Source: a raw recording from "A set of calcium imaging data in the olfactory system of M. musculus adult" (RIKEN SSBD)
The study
In vivo two-photon GCaMP imaging of the adult mouse olfactory system, from sensory neurons and their axon terminals to mitral/tufted (M/T) cells. The collection compares activity during nasal airflow (natural breathing, artificial sniffing or continuous flow) and during odors at several dilutions.

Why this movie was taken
It is trial 2 at airflow rate 100 (probably mL/min) in field posterior1, one of repeated trials at rates 50 to 300. It shows M/T cell dendrites in olfactory bulb glomeruli; the GCaMP variant is not recorded. Both panels show the same 509 x 509 µm field, 1.99 µm per pixel. Left: fluorescence in gray, fixed contrast. Right: dF/F against the mean of 0-9 s: black no change, red +30%, yellow +80%, white +150% or more, blue -25%, cyan -50%. 104 frames, 0.429 s apart, 0.0 to 44.2 s of a 45 s recording. Stimulus times are not recorded; an onset near 13 s is only inferred from sampled trials of the series, and the offset is unknown. A 3-frame running mean blurs timing; there is no motion or bleaching correction, and sniffs are not resolved.

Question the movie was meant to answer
Does fluorescence in this field change during nasal airflow at this rate, and if so where, when and in which direction?

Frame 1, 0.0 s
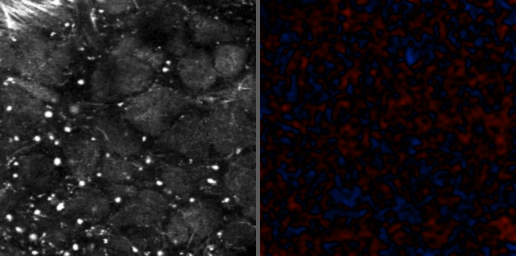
These are glomeruli of the olfactory bulb, rounded tangles of neuropil where sensory axons carrying one receptor type converge onto mitral and tufted (M/T) cell dendrites. The dim, granular domains, roughly 60-110 µm across and separated by darker gaps, fit M/T dendritic tufts filled with resting GCaMP. The gaps probably hold periglomerular cells and vessels. The compact bright spots and the fibre bundle at one corner are not identified here; autofluorescence, strongly labelled processes or overlying connective tissue are all possible.

In other work, sensory neurons respond to mechanical stimulation by airflow as well as to odorants. Their glutamate depolarises M/T tufts and raises dendritic calcium, while periglomerular and other interneurons can suppress both sensory release and M/T firing. Airflow alone could therefore raise GCaMP signal in some glomeruli and lower it in others, and this trial tests that.

For now the tufts are near baseline. The dF/F map shows only weak, patchy deviations of both signs, with no glomerulus standing out as a filled unit. A slight broad rise on one side and a small local dip at a glomerular margin could be spontaneous or breathing-linked activity, noise or tissue movement. The frame lies inside its own reference window, so this is the resting state for comparison.

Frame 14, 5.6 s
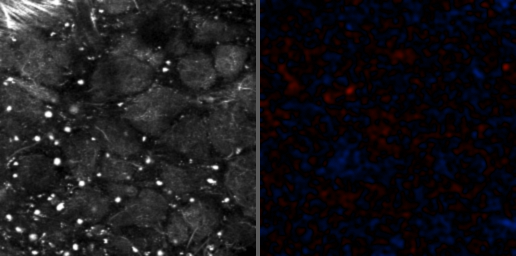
The M/T tufts stay at rest, with small fluctuations that never build into a sustained response. The glomeruli keep their outlines and dim resting GCaMP signal, while weak rises and dips move from one patch of neuropil to another, including a faint, brief rise across several glomeruli near 2.6 s. The broad rise and marginal dip noted at 0.0 s do not persist, so they were part of this flicker.

The liveliest site is a patch of neuropil at the field edge, in the corner opposite the fibre bundle. It is up at 0.0 s, down by 1.7 s, up most strongly at 3.9 s (around +30%), then falls back and is slightly down at 5.6 s. Spontaneous M/T bursts, which occur in other recordings, could produce this. So could breathing-linked input sampled too slowly to follow each cycle, or tissue movement. Any later airflow response must exceed this two-way fluctuation and last longer.

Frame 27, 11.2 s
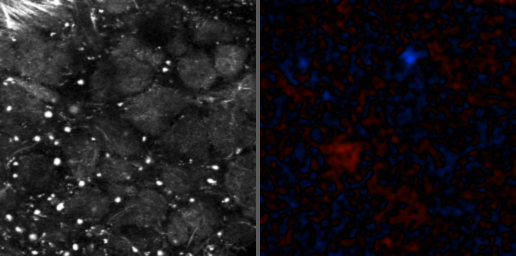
Spontaneous activity in the M/T tufts is now organised by glomerulus, though nothing is sustained across the field. One glomerulus in the lower-left quarter is slightly down at 5.6 s, up at 7.3 s, down again by 9.4 s and up at 11.2 s, by only 5-10%. Because much of its neuropil changes together, this looks more like shared tuft calcium than pixel noise. In other work, common sensory input, dendritic glutamate and gap junctions synchronise M/T cells of one glomerulus. A second glomerulus shares only the 7.3 s rise, so the units are not locked together.

Two spots about 25 µm apart at one glomerular margin behave separately. One is up about 15% at 6.4 s and down about 15% from 8.6 to 9.4 s; its neighbour then drops to near -25% from 9.9 to 11.2 s. Local inhibition, the end of a burst that raised the reference mean, or a focus shift could explain this. A thin streak at the field edge is up at 9.4-10.3 s and gone by 11.2 s, at the same place that brightened at 3.9 s, so it is probably one process that is repeatedly active or repeatedly moves into focus. None of this shows an airflow response yet.

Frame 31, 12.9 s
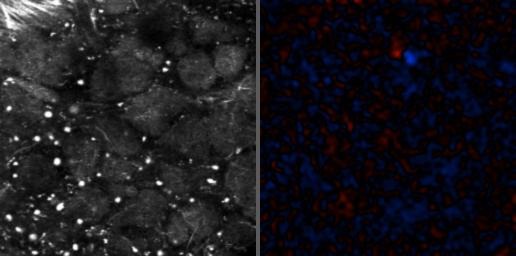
The burst of tuft calcium in the lower-left glomerulus ends here, and the field returns to scattered fluctuation just before the inferred airflow onset. Its signal is weaker by 11.6 s and mostly gone by 12.4 s. That is plausible for GCaMP decay once M/T firing or sensory input stops, though the running mean blurs the rate. Neuropil nearer the bottom centre of the field goes from slightly up at 11.2 s to slightly down from 12.0 s onward. This could be a lull after spontaneous activity or weak inhibition, but it remains close to the flicker.

The marginal patch stays near -25%, and from 12.0 s a small spot roughly 25 µm away rises beside it. Neighbouring dendrites changing in opposite directions could produce this pair, as could local displacement of a bright structure. The bright spots elsewhere show no such pairs, so a whole-field sideways shift is unlikely. No glomerulus shows an airflow response yet.

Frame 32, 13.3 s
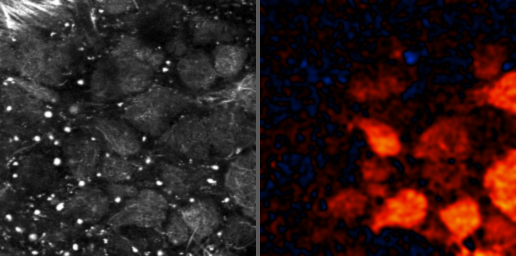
A strong, glomerulus-by-glomerulus calcium response has switched on within a single frame, at about the inferred airflow onset. At least five glomeruli rise to roughly +35-45%, far above the earlier flicker. They also brighten in raw fluorescence without shifting, so movement is unlikely. Because the signal fills each tuft and stops sharply at its border, M/T cells sharing a glomerulus are probably driven together by glutamate from airflow-activated sensory axons. The running mean likely understates the size and speed of the rise.

Recruitment is uneven: a large glomerulus between the strong responders rises only about 15%, and neuropil near the fibre bundle stays flat or slightly down. Sensory input may differ with receptor type, or local inhibition may hold some tufts back. The spontaneously active lower-left glomerulus does not respond at all, whereas the bottom-centre neuropil that had dipped is now among the strongest, so neither prior bursts nor a prior dip predicted the response. The marginal patch remains low, as before onset, so its decrease is not an airflow response.

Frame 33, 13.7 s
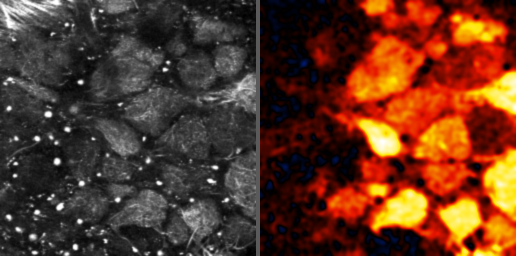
The airflow response has both strengthened and recruited more glomeruli within one frame. M/T tufts that led at 13.3 s rise to about +100% or more, the central spindle-shaped glomerulus nearing +150%. A second group, flat or barely raised before, now fills to its borders, including one near the upper edge that goes from baseline to about +80%. A common scaling would not do this, so sensory drive probably arrives later, or must first overcome a higher threshold or local inhibition, in these units. If the field is scanned slowly line by line, part of the lag could be timing, since many late units lie in the upper field.

The large glomerulus I described as weakly recruited now reaches about +60%, so it was late rather than held back. Others remain selective: two round neighbours and one dim domain stay low, and neuropil toward the fibre bundle hardly responds. The marginal patch loses its dip but lags its glomerulus.

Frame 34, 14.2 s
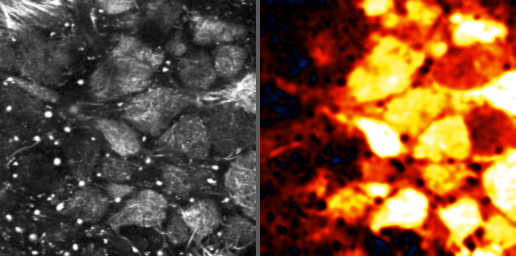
The airflow response is still building: the M/T tufts recruited late are catching up, while the earliest responders reach or pass +150%, where the display can no longer separate them. The large glomerulus between them climbs from just under +60% to around +100%, and its neighbours in the upper field reach +75-90%, all filled nearly edge to edge. Continued sensory drive, or calcium entering faster than it is cleared and GCaMP still catching up, could each produce this rise.

Differences persist between touching glomeruli. The two round neighbours rise only to about +27% and +40%, the small glomerulus below the spindle-shaped one to nearly +40%, and the dim domain beside the strongest unit stays near +15-20%. The lower-left glomerulus that was active before onset, and neuropil toward the fibre bundle, remain at baseline. Such sharp borders argue against spillover or out-of-focus light dominating; weaker receptor input or local inhibition is more likely.

Several compact bright spots stay flat, appearing as holes among responding tufts, which favours autofluorescence or calcium-unresponsive label.

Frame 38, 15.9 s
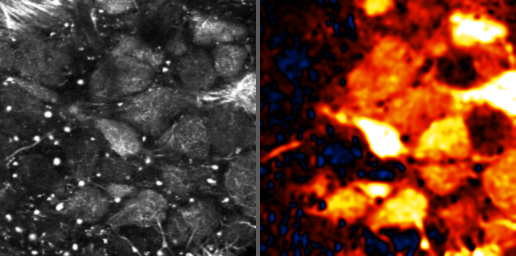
The airflow response peaks near 14.6 s and then separates into transient and lasting components, so the glomeruli differ in persistence as well as recruitment. The large upper glomerulus and its central neighbour briefly exceed +100%, then fall to about +35-45% by 15.9 s. The edge and lower-right units, among the strongest responders, also fade. The spindle-shaped glomerulus, the upper-corner unit and the strongest edge neuropil stay near or above +150%, although display saturation could hide some decline.

If airflow continues, sensory adaptation or periglomerular inhibition could curtail M/T calcium in the transient units; if it has stopped, different drive and clearance rates could explain the spread. One round neighbour returns almost to baseline. The small glomerulus below the spindle falls from nearly +40% at 14.2 s to just below baseline, and the unresponsive lower-left glomerulus beside it also slips to about -5%, consistent with inhibition or loss of tonic drive.

Fine processes sharpen at the lower and lateral edges as the tissue starts to shift sideways by under 1 µm, so a small focus change may contribute there, especially to the lower-right decline.

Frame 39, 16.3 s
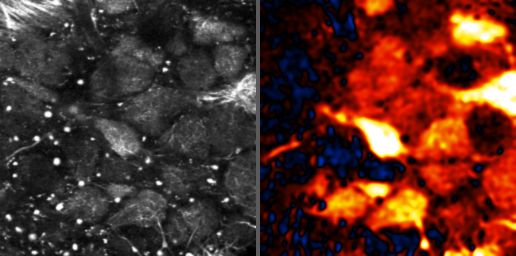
M/T calcium keeps draining from the tufts, but at different rates. The large upper glomerulus falls from about +45% to near +30%, its central neighbour from about +35% to +15%, and the strongly active round unit below them from about +85% to +55%. The first and last lose roughly a third of their signal in one frame and the central unit about half, as expected if calcium clearance and GCaMP decay dominate after drive weakens. The lower pair falls by only about a sixth to a fifth, so some sensory drive probably persists there, or clearance is slower.

The spindle-shaped glomerulus and strongest edge neuropil remain saturated. The upper-corner unit, which had stayed with them until now, drops partly below +150%, so it is declining too, only later or from a higher peak.

Neuropil beneath the spindle, including the lower-left glomerulus, spreads slightly further below baseline, to about -7%. The inner of the two touching round glomeruli is back near zero while its partner still holds about +15%. Local inhibition or loss of tonic input could explain the dip; a lingering focus offset is also possible, although glomerular outlines stay put.

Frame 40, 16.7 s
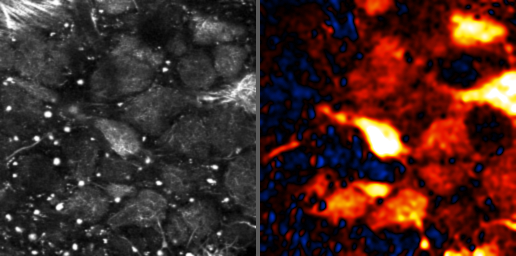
M/T calcium is still falling, and the decline now reaches the longest-lasting units. The round glomerulus between the spindle and the edge neuropil drops from about +55% to +35%, and its central neighbour from about +15% to +6%. The first again loses more than a third in one frame and the second well over half, as expected if weakened drive leaves calcium clearance and GCaMP decay to set the pace. The upper-corner unit dims, the lower pair slips more slowly, and the edge neuropil starts to break below +150%. The spindle-shaped glomerulus still sits largely at the display ceiling, so its tuft probably keeps more drive or peaked far higher.

The inner round glomerulus, near +27% at 14.2 s, now touches just below baseline across part of its area, while the dim domain on the other side of the edge neuropil stays near zero. The lower-left glomerulus holds about -6% and the one beneath the spindle reaches -10%. Undershoots confined to single glomeruli suggest local inhibition or lost tonic input, although they are small enough that focus drift could contribute.

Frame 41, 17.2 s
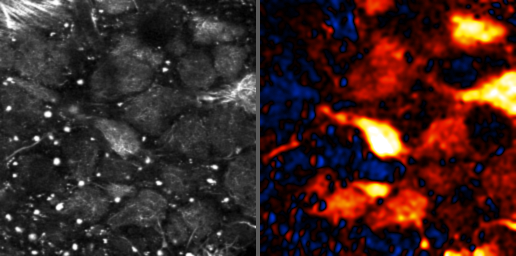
The airflow response keeps draining from the M/T tufts, but no longer at a common pace, which suggests that some glomeruli still receive input. The round glomerulus between the spindle and the edge neuropil slips only from about +35-40% to just above +30%, after losing roughly a third in each of the two previous steps. The small unit below it, by contrast, drops from about +25% to +15%, and the central neighbour is now nearly at baseline. Passive calcium clearance toward zero would not readily slow at +30%, so weak residual sensory drive is plausible, though one step is little evidence.

The right member of the lower pair now falls more clearly, from about +55% to the mid-40s. The spindle's saturated core narrows slightly, the first visible sign that its tuft is declining too, and the edge neuropil dims further.

Below-baseline signal persists beneath the spindle, in the upper round neighbour and toward the fibre bundle. Its persistence argues against frame-to-frame noise but does not separate inhibition or lost tonic input from a lasting focus offset or bleaching.

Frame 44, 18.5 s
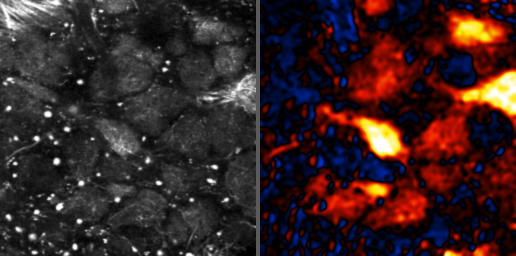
The fast decay has given way to plateaus in several M/T tufts, which strengthens the case for residual input. The round glomerulus between the spindle and edge neuropil holds just under +30% for all four time points, and the small unit below it stays near +15%. The right member of the lower pair drops by 17.6 s, then settles just under +30%. Continued airflow with adapted sensory drive would explain this, although a slow calcium-clearance phase could too. The edge neuropil goes further: it dips to about +120% at 17.6 s and climbs back to nearly +140% by 18.5 s. Clearance cannot raise calcium, so that tuft is probably still being driven. The spindle and upper-corner unit decline gradually.

The inner round glomerulus now falls below baseline almost to its borders, though only by about 4%, and the dim domain follows weakly. The dips beneath the spindle (about -11%) and in the lower-left glomerulus (about -7%) persist. Meanwhile the fine processes that brightened at the lower and lateral edges fade, suggesting that any focus shift there is partly reversing. Dips that hold or deepen as this happens, beside tufts holding steady, fit local inhibition or lost tonic input better than uniform bleaching or that focus offset, but do not prove either.

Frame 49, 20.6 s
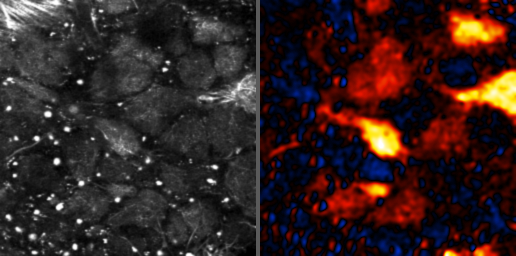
The response has become a set of independent, fluctuating tuft signals rather than one shared decay. The large upper glomerulus sags to about +17% at 19.3 s, then regains about +22% across most of its area by 20.6 s; the upper-corner unit weakens to under +60% and recovers to nearly +80% on a similar schedule. Clearance alone cannot raise calcium, so renewed or fluctuating sensory drive is likely, possibly breathing-linked. The edge neuropil instead falls from about +140% to near +105%, so the fluctuation is not common to all tufts.

Other tufts continue down. The spindle's saturated core shrinks steadily, the round glomerulus beside it slips to under +20%, and the small unit below that nears baseline, so the plateaus I described for these two at 18.5 s were temporary. The right lower-pair member holds until about 20.2 s, then drops while its partner stays raised; fine processes sharpen again at the lower edge, so focus may contribute.

The inner round glomerulus's dip barely changes. The small glomerulus beneath the spindle stays near -12%, consistent with sustained inhibition or lost tonic input.

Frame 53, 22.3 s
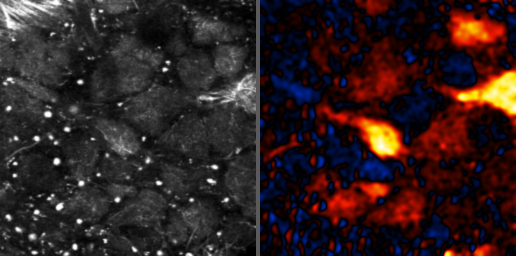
The second calcium rise in the large upper glomerulus was brief: its tuft signal stays near +20-25% until about 21.4 s, then falls to roughly +13% by 22.3 s. That is slower than the one-third loss per frame near 16 s, so input probably tapers rather than stopping abruptly. The upper-corner unit dims with it, again on a similar schedule, as shared fluctuating or breathing-linked drive could produce.

Other tufts keep their own course. The spindle and edge neuropil change little, and the round glomerulus between them holds near +17%, so their drive or slow clearance outlasts the rest. In the lower pair, the right member holds or strengthens slightly while a small bright wedge of neuropil just above the pair falls from about +70% to +47%. Diverging changes so close together weaken focus as the sole cause.

The central neighbour, once above +100%, now dips slightly below baseline, by about 4%, across much of its area. This gradual undershoot may reflect local inhibition or lost tonic input, but is small enough that bleaching could contribute.

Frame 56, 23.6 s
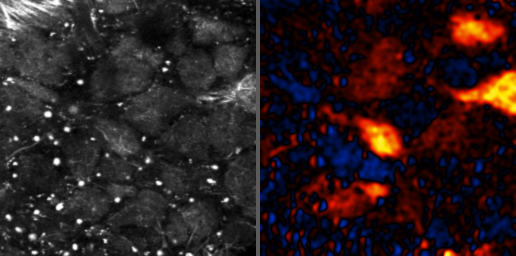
M/T calcium in the most persistent tufts now resumes a clear decline. The spindle-shaped glomerulus slips from about +105% to +75% and the edge neuropil from about +110% to +75%, while their outlines stay put. The round glomerulus between them also falls, from about +17% to +8%. The losses are spread over four time points, so sensory drive is probably tapering, with slow calcium clearance an alternative.

The lower pair separates again: the right member drops from about +20% to +8%, while its partner slips only to about +18% and the wedge of neuropil above them holds. The upper-corner unit holds or strengthens slightly as the large upper glomerulus stays weak, so the shared schedule I suggested for those two does not continue.

The dip in the lower-left glomerulus, the one that was spontaneously active before onset and then failed to respond, deepens from about -5% to -11%, so it now matches the unit beneath the spindle. Local inhibition or lost tonic input could explain this. Bleaching is unlikely, because the neighbouring central glomerulus and inner round glomerulus do not deepen; focus drift may contribute.

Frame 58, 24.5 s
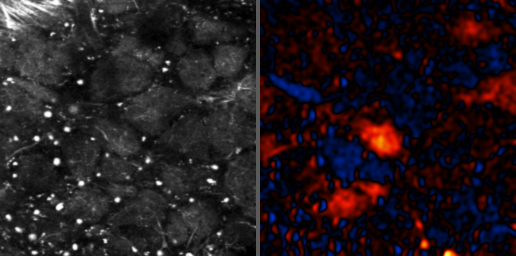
The longest-lasting M/T responses now collapse together, as expected if a shared sensory drive is withdrawn. From 23.6 to 24.5 s the edge neuropil drops from about +75% to +13%, the upper-corner unit from about +55% to +12%, and the spindle from about +77% to +48%. The large upper glomerulus and the round unit beside the spindle reach baseline. Airflow has probably stopped, roughly 11 s after the inferred onset: the same units collapse at the same time in three repeat trials at this rate, which an ebb in spontaneous breathing would not do.

The edge neuropil loses almost three-quarters of its signal in the last frame, faster than the earlier one-third losses. Fibres there also fade in raw fluorescence, but the repeats show the same drop, so loss of calcium signal is likelier than a chance focus shift.

The left member of the lower pair instead holds near +25%, even as the wedge above it weakens, so its tuft may have independent drive or slower clearance. The dips beneath the spindle and in the lower-left glomerulus shrink only slightly, to about -8 to -9%, so any inhibition or loss of tonic input there has hardly lifted.

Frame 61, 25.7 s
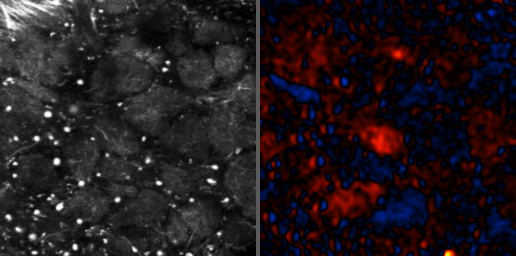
Most of the airflow response has now drained away, and suppressed glomeruli are recovering, as expected if sensory drive ended near 24.5 s. The edge neuropil goes from about +13% to +3% by 24.9 s and is at baseline by 25.3 s. The spindle falls more gradually, from about +48% to +28%, and the left lower-pair member also declines slowly, from about +26% to +16%, so residual drive or slower clearance outlasts the main response.

The lower-left glomerulus, below baseline through most of the response, returns nearly to baseline, the dip beneath the spindle halves, and the inner round glomerulus crosses just above zero. Bleaching cannot reverse this way, and the small sideways tissue shift has not reversed; lifting inhibition or returning tonic input is more likely. Meanwhile the right lower-pair member sinks to about -9% across its tuft, and the dim domain beside the edge neuropil, with neuropil near the fibre bundle, rises by about 5-7%. These opposite changes could reflect post-stimulus inhibition and disinhibition, though fading processes near the lower pair leave a focus contribution possible.

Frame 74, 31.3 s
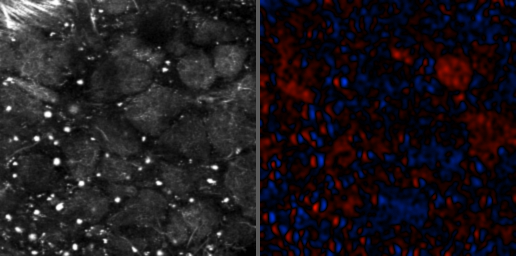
The airflow response has almost gone, and a few glomeruli that it excited weakly or suppressed now rise in its aftermath. The inner of two touching round glomeruli, below baseline during the response, climbs from about +2% at 25.7 s to about +15% by 29.6-30.5 s, then eases to about +11%. The rise fills its tuft and stops at its border, while its partner shows only a faint, brief rise near 28.3 s. Shared M/T calcium is therefore likelier than focus drift. The same glomerulus rises after the response in three repeat trials at this rate, so release from inhibition or an offset response is more likely than chance spontaneous drive. The lower-left glomerulus, also suppressed earlier, drifts to about +5%, and the dim domain at the lateral edge fluctuates around +5-10% on its own schedule.

The spindle falls to about +10%, rebounds to nearly +20% at 28.7 s, then nears baseline, so intermittent input interrupts its clearance. The left lower-pair member fades, and the right one's dip shrinks from about -10% toward -6%, as waning inhibition or returning tonic input would produce. Fibres at the opposite edge rebrighten, suggesting local refocusing there.

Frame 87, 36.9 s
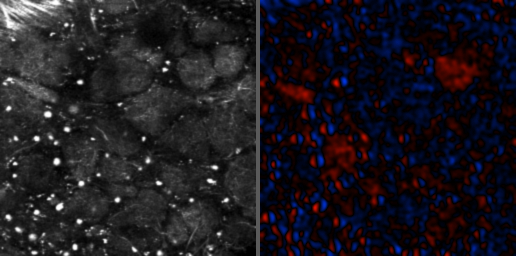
The field has largely returned to weak, glomerulus-by-glomerulus activity, with no second field-wide response. The lower-left glomerulus, the one already active before onset, reaches about +12% at 32.6-33.0 s, empties by 34.3 s and refills to about +8% by 36.9 s, while the left lower-pair unit below it is up only around 32.2 s. Such partial overlap fits fluctuating sensory input or M/T bursts shared within each tuft.

The right lower-pair member's dip returns to near -10% at 34.7 s before mostly fading by 36.9 s, so its recovery was not steady as I implied. It is deepest around the time a glomerulus above it is up by about 5-10%, which could be lateral inhibition, although one coincidence cannot show it.

The inner round glomerulus stays near +10% throughout, too long for leftover calcium clearance, so it probably has continuing drive. Because repeat trials show the same lasting elevation, this looks like an after-effect of the airflow period rather than a simple return to the state before onset. The process at the lower lateral edge that brightened before onset flares again around 34.3 s and fades; focus or its own calcium could explain that.

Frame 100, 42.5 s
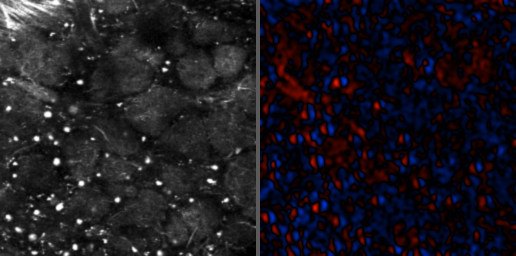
The M/T tufts remain in weak, separate activity, with each glomerulus on its own schedule and no second airflow response. The lower-left glomerulus climbs to about +14% at 38.6 s, empties by 40.3 s, partly refills to +9% at 41.6 s and fades again by 42.5 s, so its drive probably comes in bouts.

The inner round glomerulus finally declines, from near +9% at 37.8 s to about +2%. Over 5 s, that is far slower than the clearance near 16 s, so its input probably wanes gradually. Its partner rises weakly to about +6% by 39.5 s and stays near +4%.

The right lower-pair member dips to about -7% at 38.6 s and -9% at 40.8 s, once with the lower-left unit high and once with it low, so inhibition from that unit alone is unlikely.

Bright spots show matching rise-dip pairs because the tissue still sits about 1 µm sideways of baseline, a shift that arose mostly between 15 and 17 s; this cannot explain whole-tuft changes, but could produce the streaks near the fibre bundle.

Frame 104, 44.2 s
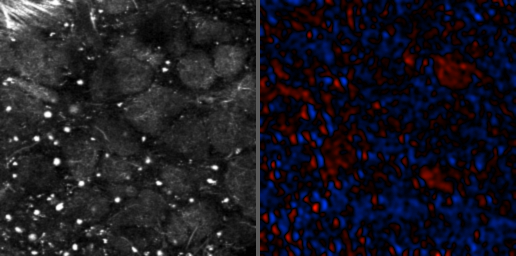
M/T tufts are still changing in separate, weak bouts as the recording ends. A small glomerulus in the lower-right quarter climbs from near baseline at 42.5 s to about +10% by 44.2 s, and the inner round glomerulus recovers from about +2% to +7% as its touching partner fades to just below baseline. The decline I described at 42.5 s was therefore a pause, and its drive had not ended. The lower-left glomerulus stays near +4-5%.

Below the rising small unit, a weak dip of about 3-5% spreads across neighbouring neuropil by 43.8 s. Lateral inhibition could produce it, but the dip crosses glomerular borders and is no larger than the bleaching or focus drift that could be present, so those are equally plausible.

Over the whole trial, airflow probably drove one strong, mostly positive response from 13.3 s to about 24.5 s, uneven across glomeruli in size, onset and persistence. Dips were weaker and confined to a few units, including the lower-left glomerulus, and several reversed after the collapse; their inhibitory origin remains unproven.

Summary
In an olfactory bulb glomerulus, sensory axons of one receptor type excite M/T dendritic tufts, while local interneurons can limit transmitter release and firing. From 0 to 12.9 s most tufts showed only small fluctuations. At 13.3 s at least five glomeruli rose together to roughly +35-45%. By 13.7 s many more had joined, and the strongest reached +150% near 14.2-14.6 s.

The glomeruli then diverged. Some lost most of their signal by 16-17 s, several plateaued or rose again, and the spindle-shaped glomerulus, edge neuropil and upper-corner unit stayed high for about 10 s. Adaptation, local inhibition and different clearance rates could each contribute. A few glomeruli fell below baseline during this period. The lasting responses collapsed at about 24-25 s, probably because airflow ended. Some suppressed glomeruli then rose above baseline, the inner round one to about +15%, and weak activity in single glomeruli continued to 44.2 s.

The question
Largely answered for this field. Fluorescence rises in most glomeruli across the centre, the lower field and the edge opposite the fibre bundle, starting at 13.3 s, peaking near 14.6 s and mostly ending by 25.7 s. The 13.7 s frame shows the extent, 17.2 s the selective persistence, and 24.5 s the collapse. Neuropil toward the fibre bundle and the lower-left glomerulus do not rise. Decreases are weaker, about -12% beneath the spindle, -6 to -11% in the lower-left glomerulus and -4% in the inner round one. They are less secure, but they recur in repeat trials and lift after the collapse while the tissue's small sideways shift persists, so bleaching and that shift do not explain them; focus is not excluded. Stimulus times and a no-airflow control are missing, but three repeats at this rate peak and collapse at the same times, as a timed stimulus would produce. In other work airflow activates sensory axons in about half of glomeruli (PMC13116878). One trial at rate 50 had a similar peak but a weaker plateau, too little to establish dependence on rate.

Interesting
1. Persistence differs from recruitment. Near the lower edge, a glomerulus above +100% at 13.7 s is almost silent by 17.2 s, while the spindle stays saturated. This could reflect adaptation of receptor-specific input or presynaptic inhibition. I am confident of the divergence, not the cause. Imaging sensory terminals alongside M/T tufts, with and without GABA-B blockade, would separate them.

2. Suppressed glomeruli rebound. The inner round glomerulus is weakly up at 13.7 s, slightly below baseline at 17.2-23.6 s, then up 10-15% from about 27 s, fading slowly; the lower-left glomerulus is suppressed without an initial rise and also ends above baseline. The repeats show the same sequence, so unrelated spontaneous activity is unlikely. Inhibition followed by disinhibition, or an offset response, could do this. Confidence is good for the sequence, low for the mechanism. Interneuron silencing would test it.

3. Fine processes joining responding glomeruli, notably at the edge and beside the spindle, brighten at 13.7-17.2 s and fade by 24.5 s. They may be M/T dendrites carrying the same calcium signal, but focus shift is a serious alternative. Volumetric imaging with a calcium-insensitive label would decide.

